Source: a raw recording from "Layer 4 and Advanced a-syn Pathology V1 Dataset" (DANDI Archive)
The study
Alpha-synuclein preformed fibrils, which seed Lewy-like aggregates, were injected into mouse primary visual cortex (V1), and neuronal calcium was imaged there in vivo: layer 4 at 3-6 months after injection, and another mouse line at an advanced stage.

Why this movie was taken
It is one of many runs collected to follow V1 activity after injection. Live Scnn1a-Cre:GCaMP8s mouse 1388, 4 months after injection; the file does not say whether it received fibrils or was a control. The run is labelled DG, read as drifting gratings; stimulus times are not stored. Two-photon imaging of GCaMP8s, targeted mainly to layer 4 excitatory neurons, which brightens when they fire and does not label aggregates. Left: fluorescence, fixed contrast. Right: dF/F of the same field against each pixel's 30th percentile in this clip, 0% black to +106% white; fine speckle is noise, embossed edges are tissue motion. Recorded at 10 frames/s, 4 averaged, so 0.4 s per frame; 150 frames, 0-59.6 s, excerpted from raw frames 167-766 of 1500. Frames were rigidly aligned and smoothed; bleaching was not corrected. Averaging blurs fast events. Spatial scale is not recorded; the view may be rotated or mirrored. The excerpt was not chosen for its content.

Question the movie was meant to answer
Which cells, if any, change in fluorescence during this visual stimulation run, when, and are the changes shared between cells?

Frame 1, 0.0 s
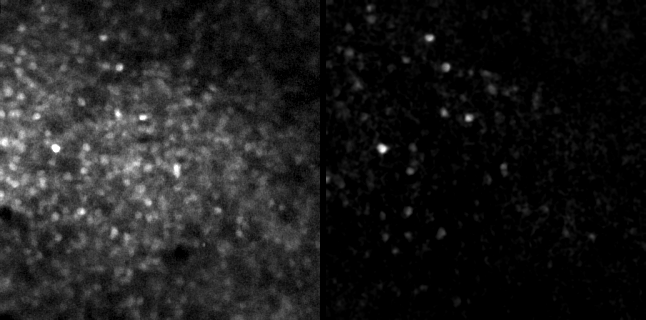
The field is a living sheet of mouse primary visual cortex, packed with small somata of mainly layer 4 excitatory neurons expressing GCaMP8s. In V1 generally, these cells receive visual input from the thalamus and relay it to other cortical layers. When one spikes, voltage-gated calcium channels open, calcium binds the sensor and fluorescence rises within tens of milliseconds, then falls as calcium is cleared. Many V1 neurons prefer particular grating orientations or directions, so successive gratings should recruit different sparse subsets, whereas running or arousal can modulate many cells together. The run can show which neurons respond and whether they do so together; it cannot show aggregates, and this mouse's treatment is unknown.

At this moment the population is sparsely active. One soma stands far above its own low-level baseline in dF/F, four or so others are moderately raised, and a scatter of neighbours is weakly raised, while most cells stay near baseline. Several cells bright in raw fluorescence barely register in dF/F, so their brightness probably reflects expression or resting calcium rather than current firing. The dark gaps among the somata are probably blood vessels. With no earlier frame, these active cells could be rising or already decaying, and no stimulus can be assigned.

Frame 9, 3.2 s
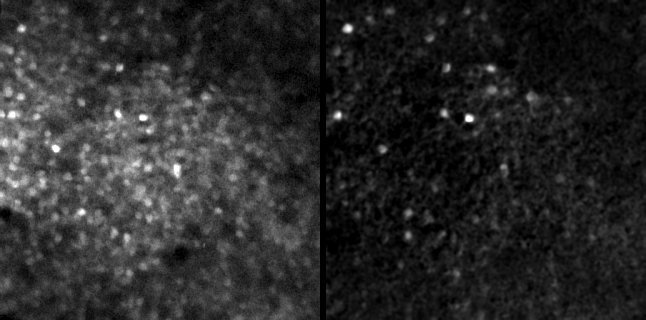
Activity is passing from one sparse set of neurons to another rather than rising across the whole population. The soma that dominated at the start loses about half its signal over 3 s, so it was already at or past its peak. GCaMP8s usually decays faster than this after a brief burst, so its firing probably tapered off rather than stopping at once. A close neighbour flares beside it only at 0.8-1.2 s and is silent by 2.0 s, as a short burst would look. The uppermost of the initially active cells also fades.

Meanwhile, a neuron that was moderately active at the start dips, then climbs to become one of the strongest by 2.8-3.2 s. Two others, widely separated on the cell-dense side, become strong late: one flares at 1.2 s, falls back and surges at 2.8 s, while the other jumps mainly at 3.2 s. A small cluster appears at about 1.2 s, dips near 2.0 s and returns. These staggered onsets fit cells with different tuning or spontaneous firing, but without stimulus times neither can be assigned.

The diffuse signal is raised on the dense side at 0.8-1.2 s, vanishes by 2.0 s, then rises across the whole tissue at 2.8-3.2 s. Shared neuropil activity could do this; a focus change could also contribute.

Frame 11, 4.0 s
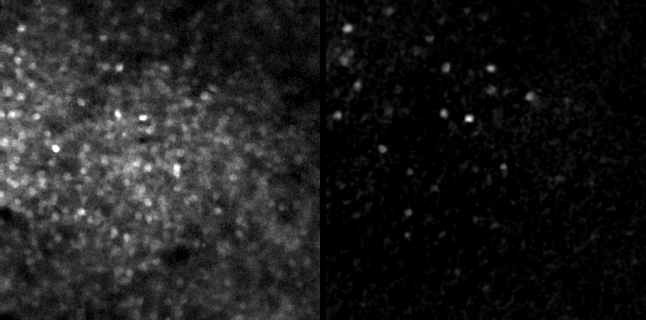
The same sparse set of neurons stays active, while the faint signal shared across the tissue between them drops away. The strongest soma and several others remain well above baseline through 4.0 s. That is long for a single brief burst reported by GCaMP8s, so these cells are probably still firing repeatedly.

Individual cells still diverge. A soma near the field edge loses much of its signal by 4.0 s, and one of a pair of weakly active cells fades. One neuron on the far side of the active group peaks at 3.6 s, then eases back. At 4.0 s two cells, near baseline until then, become weakly active, too recently to call a lasting response.

The diffuse drop, mostly between 3.6 and 4.0 s, spans cell-rich and cell-poor areas alike. It could be shared axonal and dendritic activity subsiding, but a small focus shift would look similar. It also lowers the signal over somata, so slight dimming there need not mean less firing.

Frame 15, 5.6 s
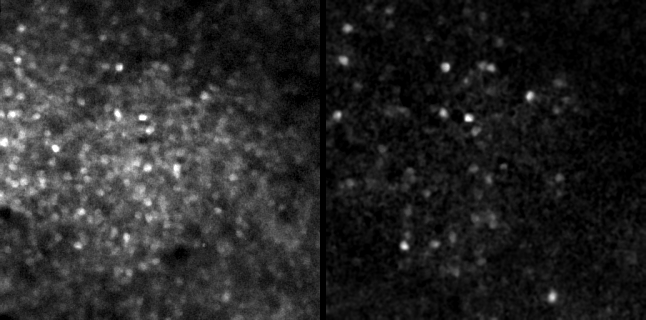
A new group of neurons joins the active set while most of the earlier strong cells keep signalling, so the population broadens rather than swapping one set for another. Two widely separated somata, both near baseline at 4.4 s, begin to brighten at 4.8 s, are strong by 5.2 s and stay high at 5.6 s. A neighbour of one of them and a small cluster rise more weakly over the same period. This near-shared onset could reflect a common visual input or arousal change, or coincidence.

Other cells keep their own timing: one near the field edge climbs from 4.0 to 4.8 s, another dips and recovers by 5.6 s, and two earlier-active cells fade.

The diffuse signal falls further at 4.4 s, then rebounds from 4.8 s. Shared neuropil activity would fit, but slight tissue movement or refocusing, suggested by dark-edged somata at 5.6 s, could contribute. It cannot easily explain the two strong, localised responses, which are probably real bursts of firing.

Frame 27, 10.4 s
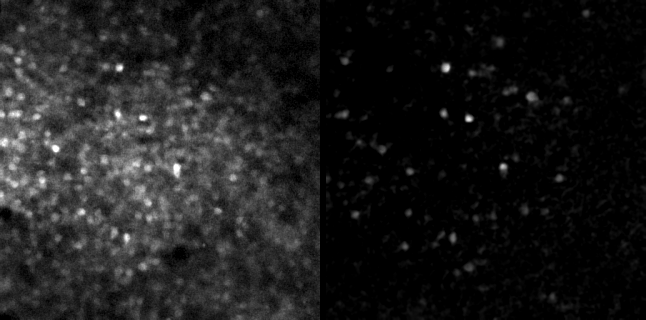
The active set thins and keeps turning over, with each neuron declining on its own schedule. Two strong cells at 5.6 s separate clearly: the isolated soma near the tissue edge declines from 6.0 s, is down by about 40% at 7.2 s and has mostly faded by 8.0-8.4 s, while another, far from it, holds its level until about 7.6 s and weakens only after 8.0 s. Their responses therefore differ in time course although they began together, which argues against one shared drive fully controlling both.

Two nearby cells also diverge: one strengthens through about 7-9 s as the other weakens after 8.0 s, and by 10.4 s their ranking has reversed again. Another neuron climbs from weak at 5.6 s to strong at 7.2 s, eases, then is prominent again at 10.4 s, probably renewed firing. One soma remains strong almost throughout, with a dip near 8.8-9.2 s.

The diffuse signal peaks at 7.2 s, then falls unevenly, with a partial rebound near 9.4 s, to its lowest by 10.4 s. Quieter neuropil or a focus shift could explain this, so weak somatic dimming is uncertain. Without stimulus times, tuned and spontaneous activity remain inseparable.

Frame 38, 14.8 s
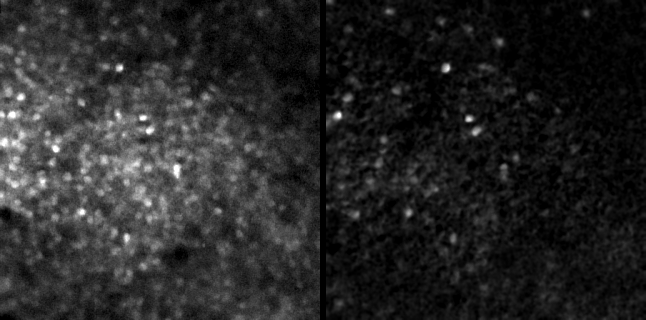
Activity is shifting toward the side of the field where the somata are most densely packed, while a few neurons keep signalling. Two strongly active cells persist throughout, so they are probably still firing repeatedly. Beside one of them, a soma near baseline at 10.4 s becomes weakly active from 10.8 s, jumps at 12.4 s and stays high, a lasting overlap rather than shared onset.

On the dense side, recruitment comes in two steps. One neuron rises from 12.4 s and is strong at 12.8 s, then declines unevenly to weak by 14.8 s. Three others, well separated and near baseline at 12.8 s, all jump together at 13.2 s, so they probably received a common input, which could be visual or an arousal change. They then part: two fade partly within about a second, while the third, at the field edge, keeps climbing to become the strongest by 14.8 s. Several earlier-active cells on the opposite side fade at different times.

The diffuse signal is lopsided at 12.8-13.2 s, higher on the dense side, nearly vanishes at 13.6 s, then spreads broadly by 14.8 s. Regional neuropil activity would fit the shared jump, but tissue tilt could contribute; the individual rises outlast the diffuse patch, so they are probably real firing.

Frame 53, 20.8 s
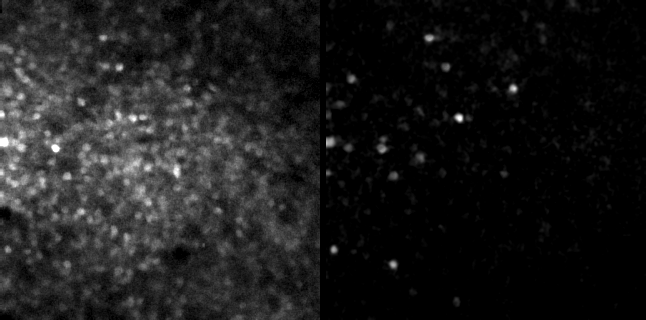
The network switches from one active set to another, with the closest thing yet to a shared onset. Most neurons active at 14.8 s dim by 16.0 s and are weak by 16.8 s, including the strong cell at the dense edge. At 16.4 s several widely scattered somata jump within one frame, and at least five are clearly active by 16.8 s, though a few were already faintly raised at 16.0 s. A common input, such as a new grating, or an arousal change could recruit them together, but stimulus timing is missing.

They do not then behave as one unit: three weaken to a low near 18.8 s and recover by 20.0 s, while another stays strong throughout. The long-active soma above them instead drops at about 19.6 s.

Nearby cells also differ in timing. A once-dominant neuron has already faded when its immediate neighbour, weakly active since 15.6 s, surges at 18.8 s and stays strong, suggesting different tuning or inputs. A third nearby cell flares briefly around 18.4 s.

The diffuse signal rises near 17.6-18.0 s and is very low by 20.8 s, yet local responses remain, so somatic activity does not simply follow it.

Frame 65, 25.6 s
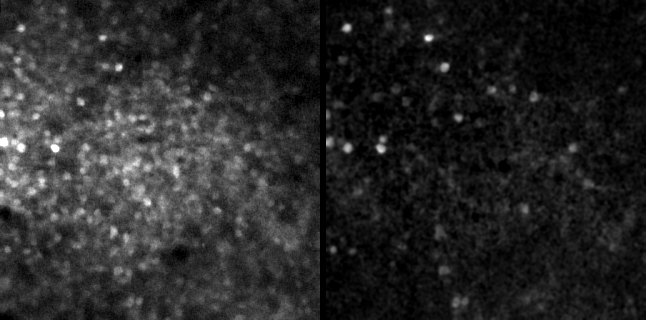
The network falls into its quietest stretch so far, then recruits a set that is about half familiar. Nearly all cells active at 20.8 s dim together by 21.6-22.4 s, ten of eleven falling below half, as the diffuse signal almost vanishes. The shared dimming could mean less common drive, but a focus shift may exaggerate it. One central soma recovers strongly at 23.2 s, then weakens, while two others of the earlier set fade without returning in this interval.

Recruitment follows in steps. By 24.8 s a soma near the tissue edge, near silent at 24.0 s, is strongly active, and one of two adjacent cells flares; the pair overlaps at 25.2 s, then the first eases as its neighbour takes the lead at 25.6 s. That neighbour is the soma that dominated at 0 s, so the same neuron can be recruited again after a long pause. Several members of the 20.8 s set strengthen again, while scattered cells, including some on the previously quiet side, become weakly active. A new grating or arousal could drive this.

The diffuse signal peaks briefly at 23.2 s with little somatic recruitment beyond the central cell, then rises again by 25.6 s, so neuropil activity or tissue movement remains possible and the weakest new responses are uncertain.

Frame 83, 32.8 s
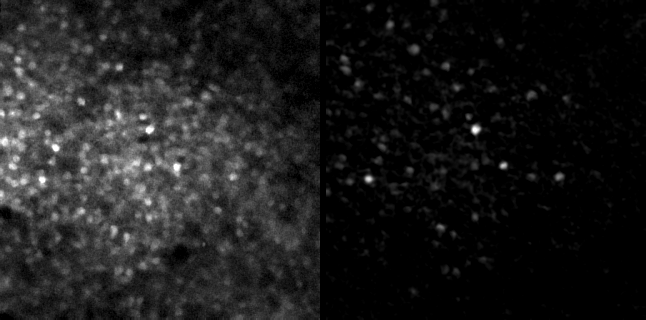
The network hands over from the set recruited near 25 s to another, in steps that end in a near-shared recruitment at 31.2-31.6 s. The dominant cell of the adjacent pair peaks near 26.5 s and declines, a close neighbour of that pair fades to weak by 28.8 s, and the soma near the tissue edge holds until 28.4 s before fading. Another declines slowly over several seconds and is weak by about 31 s.

New neurons join. One builds from 28.4 s, flares at 29.2 s and decays over the next few seconds. Another builds from weak at 26.8 s to a peak at 30.0-30.8 s and remains strong, probably because firing intensifies and continues. At 31.2-31.6 s about ten scattered cells rise together, including an isolated one on the sparser side, so a common input, visual or arousal-related, is likely; some persist, but several drop by 32.8 s. Near a dark gap, one soma is strong from 30.0 to 31.6 s, then fades as a close neighbour surges at 32.4 s.

The diffuse signal falls first on the sparser side near 28.8 s, rebounds, then nearly vanishes everywhere at 32.8 s. Embossed edges suggest tissue movement contributes, so the weaker shared dimming is uncertain; the strong surge persists through it and is probably real firing.

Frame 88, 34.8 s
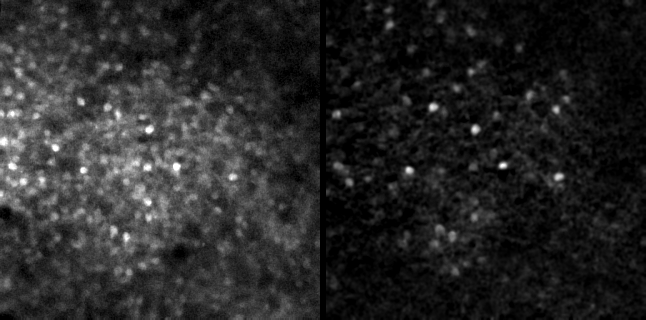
The network goes quiet, then recruits a large group of neurons within less than a second while a small core keeps signalling. From 32.8 to 34.0 s most weakly active cells fade along with the diffuse signal, and a strong cell on the dense side declines steadily and does not recover. The neuron that surged beside the dark gap stays strong to 34.8 s, probably through continued firing, and two other active cells also persist.

At 34.4 s two separated somata, only faint at 34.0 s, brighten together and are strong by 34.8 s. A third, on the sparser side, emerges mainly at 34.8 s, and about a dozen more, some in a small cluster, rise less strongly over the same two frames. This is the broadest near-shared onset so far, and it fits a common input such as a new grating or arousal change better than coincidence.

The diffuse signal rebounds at the same time, which would fit shared neuropil activity. A dark edge beside one persistent soma suggests tissue movement too, so that cell's apparent strengthening is uncertain; the strong new somatic rises are too local for movement to be the likely cause.

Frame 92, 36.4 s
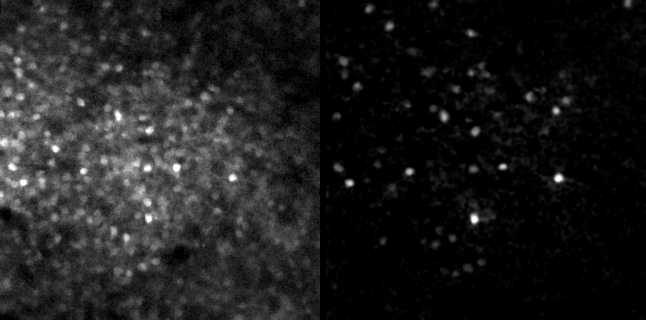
Recruitment continues for about another second, so the shared onset widens before neurons settle into individual time courses. More cells join at 35.2 s, among them a weakly active dense-side soma that becomes strong in one frame. One of the neurons strong at 34.8 s dims by 35.2 s, and its near neighbour flares at 35.6 s and stays active. A separate neuron, part of a faint patch, jumps at 35.6 s and is among the brightest by 36.4 s, while a small cluster nearby fades. On the sparser side two cells part company: the recruit from 34.8 s peaks at 35.2 s and then eases, whereas the longer-active cell keeps strengthening, probably through repeated firing.

The diffuse signal peaks at 35.2 s, then nearly vanishes by 36.4 s. Several somata dim with it, so part of their decline may be shared background or focus change, but the two brightening cells run against it. Some scattered cells toward the upper dense side stay weakly but more distinctly active by 36.4 s. The persistent soma with the dark edge dims as that edge disappears, supporting the earlier caution that movement inflated its signal.

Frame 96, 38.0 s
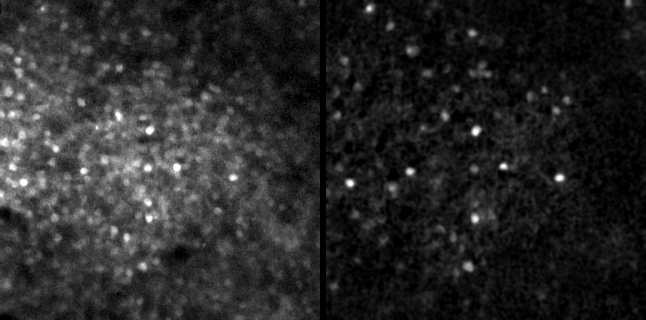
A core of neurons keeps signalling while individual members move in opposite directions, so the network is reweighting its active set rather than replacing it. A central soma, moderately active at 36.4 s, climbs steadily and is among the strongest by 37.6-38.0 s, probably because its firing intensifies. The soma that dominated below it eases from 37.6 s although the diffuse signal is rising around it, so reduced firing is likely. At least three other core cells stay strong throughout.

Late recruits appear at separate sites. A soma near the upper tissue edge dips at 37.2 s, then is strong at 38.0 s; another nearby builds more gradually, and a third, toward the opposite edge, brightens mainly at 38.0 s. Several scattered weak cells fade meanwhile.

The diffuse signal rebounds from 37.6 s, becoming stronger on the dense side by 38.0 s. Neuropil activity is possible, but a dark edge returns beside one persistent soma, so tissue movement again makes its apparent gain unreliable.

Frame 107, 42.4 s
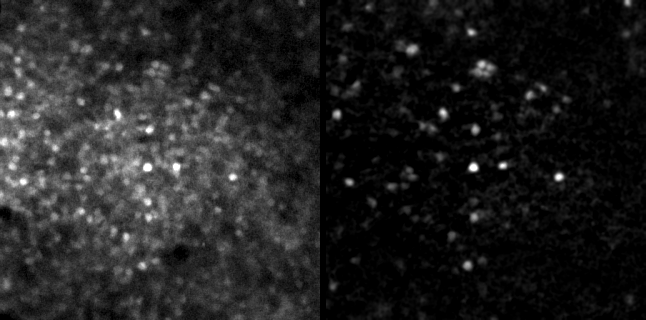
The active set reaches its broadest so far, roughly twenty or more neurons at once, even though several of the 38 s core cells weaken. The central soma that had climbed to its peak holds through 38.8 s, then drops to moderate by about 40 s. Three other core cells, including one near the upper tissue edge, weaken on separate schedules. At 41.2-41.6 s two neurons surge within a frame of each other: one just below the central soma, only weakly active until 40.8 s, and one above and to the side of it. Both stay strong at 42.4 s although the diffuse signal has largely dropped, so these are probably real bursts of firing, perhaps with a common input.

A tight cluster of neighbouring cells builds from 38.8 s. One member dominates at 40.8-41.6 s, and several are raised together by 42.4 s. This overlap could reflect shared input, though overlapping out-of-focus fluorescence may contribute. A dense-edge soma peaks near 39.4 s, and a small group nearby flares around 40.8 s, then fades.

The diffuse signal is again lopsided at 40.8 s and broad at 41.6 s with embossed edges, so the weakest changes then may be tissue movement.

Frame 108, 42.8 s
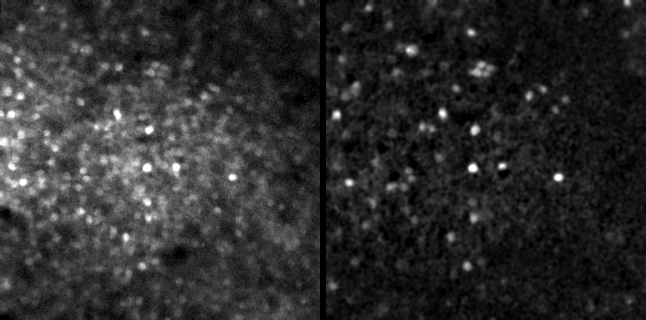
The same sparse set of neurons keeps signalling, with no clear new strong recruit, while the diffuse signal that had collapsed at 42.4 s returns across most of the field within one frame. Renewed shared axonal and dendritic activity could do this. However, soma-sized dark spots and dark edges appear with it, including one beside a persistently active soma, so a small shift or refocusing of the tissue probably contributes. Some dark spots could also be silent cell bodies standing out against brighter neuropil.

The strongest central soma and the isolated one on the sparser side stay high through both the collapse and the rebound, which supports continued firing. A soma above the central one and another on the dense side gain signal, but partly in step with the background, so more firing is uncertain. The tight cluster instead dims slightly, its former leader most, against the diffuse rise. Its shared activity may be starting to subside, though one frame cannot establish that.

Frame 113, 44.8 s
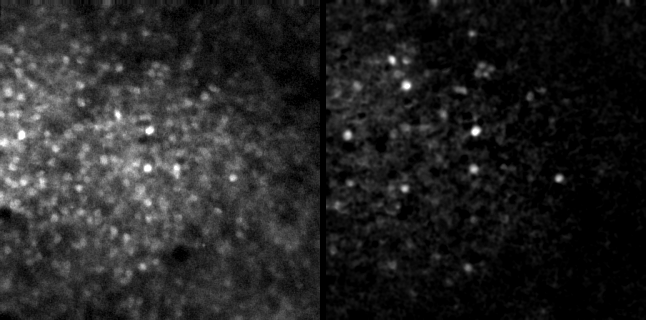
The active set shifts toward the dense side through a brief, near-shared onset there, and then begins to shrink. Two separated neurons brighten from 42.8-43.2 s and are strong by 43.6 s, when a third emerges. A common input, such as a new grating, could recruit them, though coincidence remains possible. One of the first two rises as a cell a few soma-widths away fades, so nearby cells again differ in timing. The other eases from 44.4 s, as a shorter burst might. A fourth soma, only faint at 44.4 s, becomes strong at 44.8 s.

Most older members start to fade after 44.0 s, and the number of clearly active cells falls from about 25 at 43.6 s to about 14 at 44.8 s. The strongest central soma weakens mostly by 44.4 s, and a neuron up and to one side of it drops from 44.4 s. The tight cluster keeps fading, supporting the suggestion that its activity is subsiding. The soma just above the central one stays strong as the background falls, so its gain was probably real firing.

By 44.8 s the diffuse signal nearly vanishes on the sparser side but persists on the dense side. With streaked, embossed edges, tissue movement may contribute, leaving the isolated sparse-side cell's dimming uncertain.

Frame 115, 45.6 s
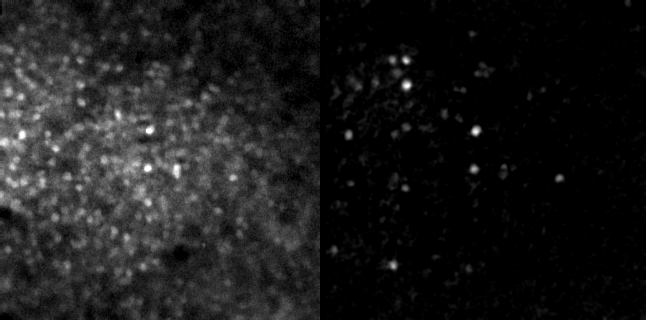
The set that had been active since about 35 s switches off almost as a whole. Of 25 neurons clearly active at 43.6 s, 23 have fallen below half by 45.6 s, including the tight cluster, two dense-side cells and most of the central group. They fade over about one to two seconds at differing rates, which looks more like firing that ends than like a sudden focus jump. Loss of a common drive is the simplest explanation, for example a grating ending or an arousal change, but stimulus times are missing. The diffuse signal collapses over the same period, so quieter neuropil probably goes with it.

A few cells run against the fall. In a close pair on the upper dense side, the stronger member weakens from 45.2 s as its neighbour brightens sharply and leads by 45.6 s. Far from them, toward the lower tissue edge, a soma that was faint at 44.8 s brightens over both steps and stands out by 45.6 s, so a new burst is likely.

The soma just below the pair and the upper central one stay strong, consistent with continued firing. The isolated sparse-side cell is still active but declining.

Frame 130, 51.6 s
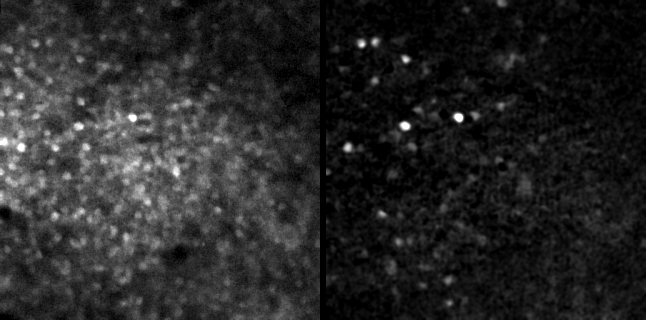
A different set of neurons takes over as the old core finishes fading. Two of them start together at 46.0 s, one near the upper central soma and one on the dense side; others join by 46.8 s, including two more on the dense side. The first two are very strong by 48.4 s and stay so through 51.6 s, probably through repeated spiking; they reach the display ceiling, so their true peak may be higher. A shared input such as a grating could recruit this set, but stimulus times are missing. Silent somata keep nearly the same brightness across the change, so a focus jump is unlikely to explain it.

The upper central soma fades as the new cell near it rises. The lower central and isolated sparse-side cells are weak by 48.8 s, and the soma below the upper pair weakens. The lower-edge cell surges to a peak near 47.2 s, stays clearly active until about 50 s, then declines. In the upper dense-side pair, one soma appears by 46.8 s and its neighbour joins from 50.0-50.4 s; here their activity overlaps.

The diffuse signal builds slowly from the sparse side, then spreads. Neuropil activity could contribute, but dark spots suggest some tissue displacement, so weak late rises are uncertain.

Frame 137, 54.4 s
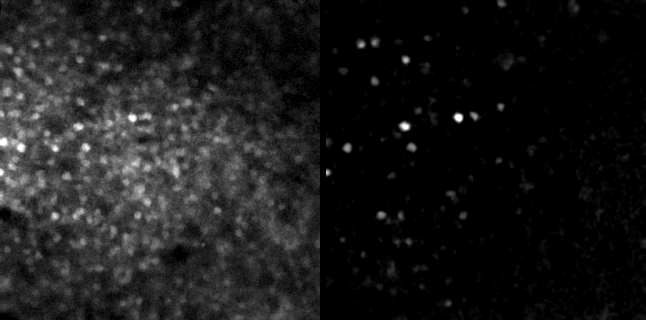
Two neurons sustain the network's strongest activity while a few weaker cells join around them. The pair that started together at 46.0 s remains bright about 8 s later, even as the diffuse signal collapses at 54.0 s, so both are probably still firing repeatedly. Their similar time courses fit a shared drive, but separate sustained inputs could look the same.

A soma at the dense-side edge emerges at 52.8 s and persists. By 53.6 s, the cell just below one of the strong pair brightens, and two lower somata become distinct, one beside an already active cell that had dipped and recovered. They outlast the background's collapse, making local firing likely. Two small cells next to the same strong neuron rise at 52.0-52.4 s but fade by 54.0 s, a briefer response.

In the upper dense-side pair, the later recruit becomes weak by 52.4-52.8 s, then returns by 53.6 s while its partner stays active, so their overlap is not lockstep. The diffuse rise at 52.8 s brings dark spots, so tissue movement may contribute again.

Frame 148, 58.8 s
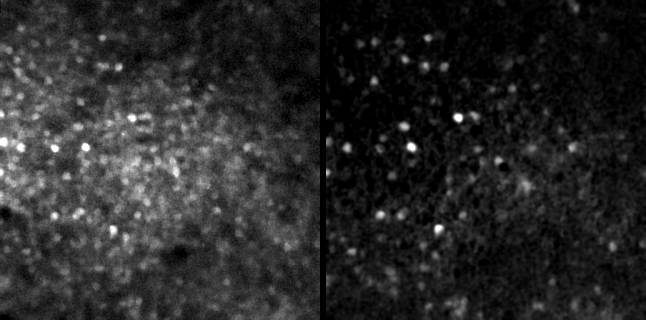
The two neurons that have fired together since 46.0 s now separate, which weakens the idea that one shared drive sustains both. The one near the upper central soma stays very strong to 58.8 s, about 13 s after onset, while its dense-side partner eases without stopping. The cell just below that partner, which has been building since about 54 s, overtakes it by 58.0 s; the two overlap for several seconds, so this is a gradual change of rank rather than a switch.

Other neurons join at separate times and for different durations. A soma near the upper tissue edge, last strong between about 16 and 31 s, returns from 56.0 s and peaks near 57.2 s, again showing that individual cells are reused. A central soma, faint at 56.0 s, flares at 56.8 s and is weak by 58.0-58.4 s, as a short burst might look. Another, below it, peaks around 56.4-56.8 s and then declines. A lower soma instead climbs from faint at 57.2 s to among the strongest at 58.8 s, and an isolated sparse-side cell builds more slowly.

In the upper dense-side pair, the later recruit surges at 54.8-55.2 s, then fades. The diffuse signal falls by 57.2 s and rebounds, mainly over the centre and sparse side; a dark-edged soma there suggests tissue movement contributes, so the weakest late gains remain uncertain.

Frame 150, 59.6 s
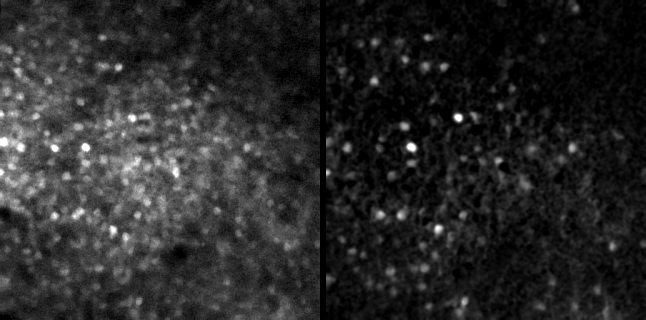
The recording ends with a modest fraction of the neurons active, more than in most of the first half minute, and two cells dominate. The neuron near the upper central soma and the dense-side neuron that recently took over both stay very strong, so they are probably still firing repeatedly. The lower soma that had just climbed eases slightly. In a nearby pair, one member weakens while its neighbour gains at 59.6 s. A small cell just below the dense-side leader also brightens, mainly in the last frame, and a shift could contribute because dark spots appear nearby. The diffuse signal subsides over the centre, so slight dimming of several upper cells need not mean less firing.

Over the minute the population moved through about four successive active sets, changing most sharply near 16, 31-35 and 45-46 s. At those times many neurons switched off or on together, while within each set cells kept their own timing. This points to a shared drive that selects the set, on top of cell-specific inputs. Without stimulus times or treatment identity, neither tuning nor an effect of fibrils can be inferred.

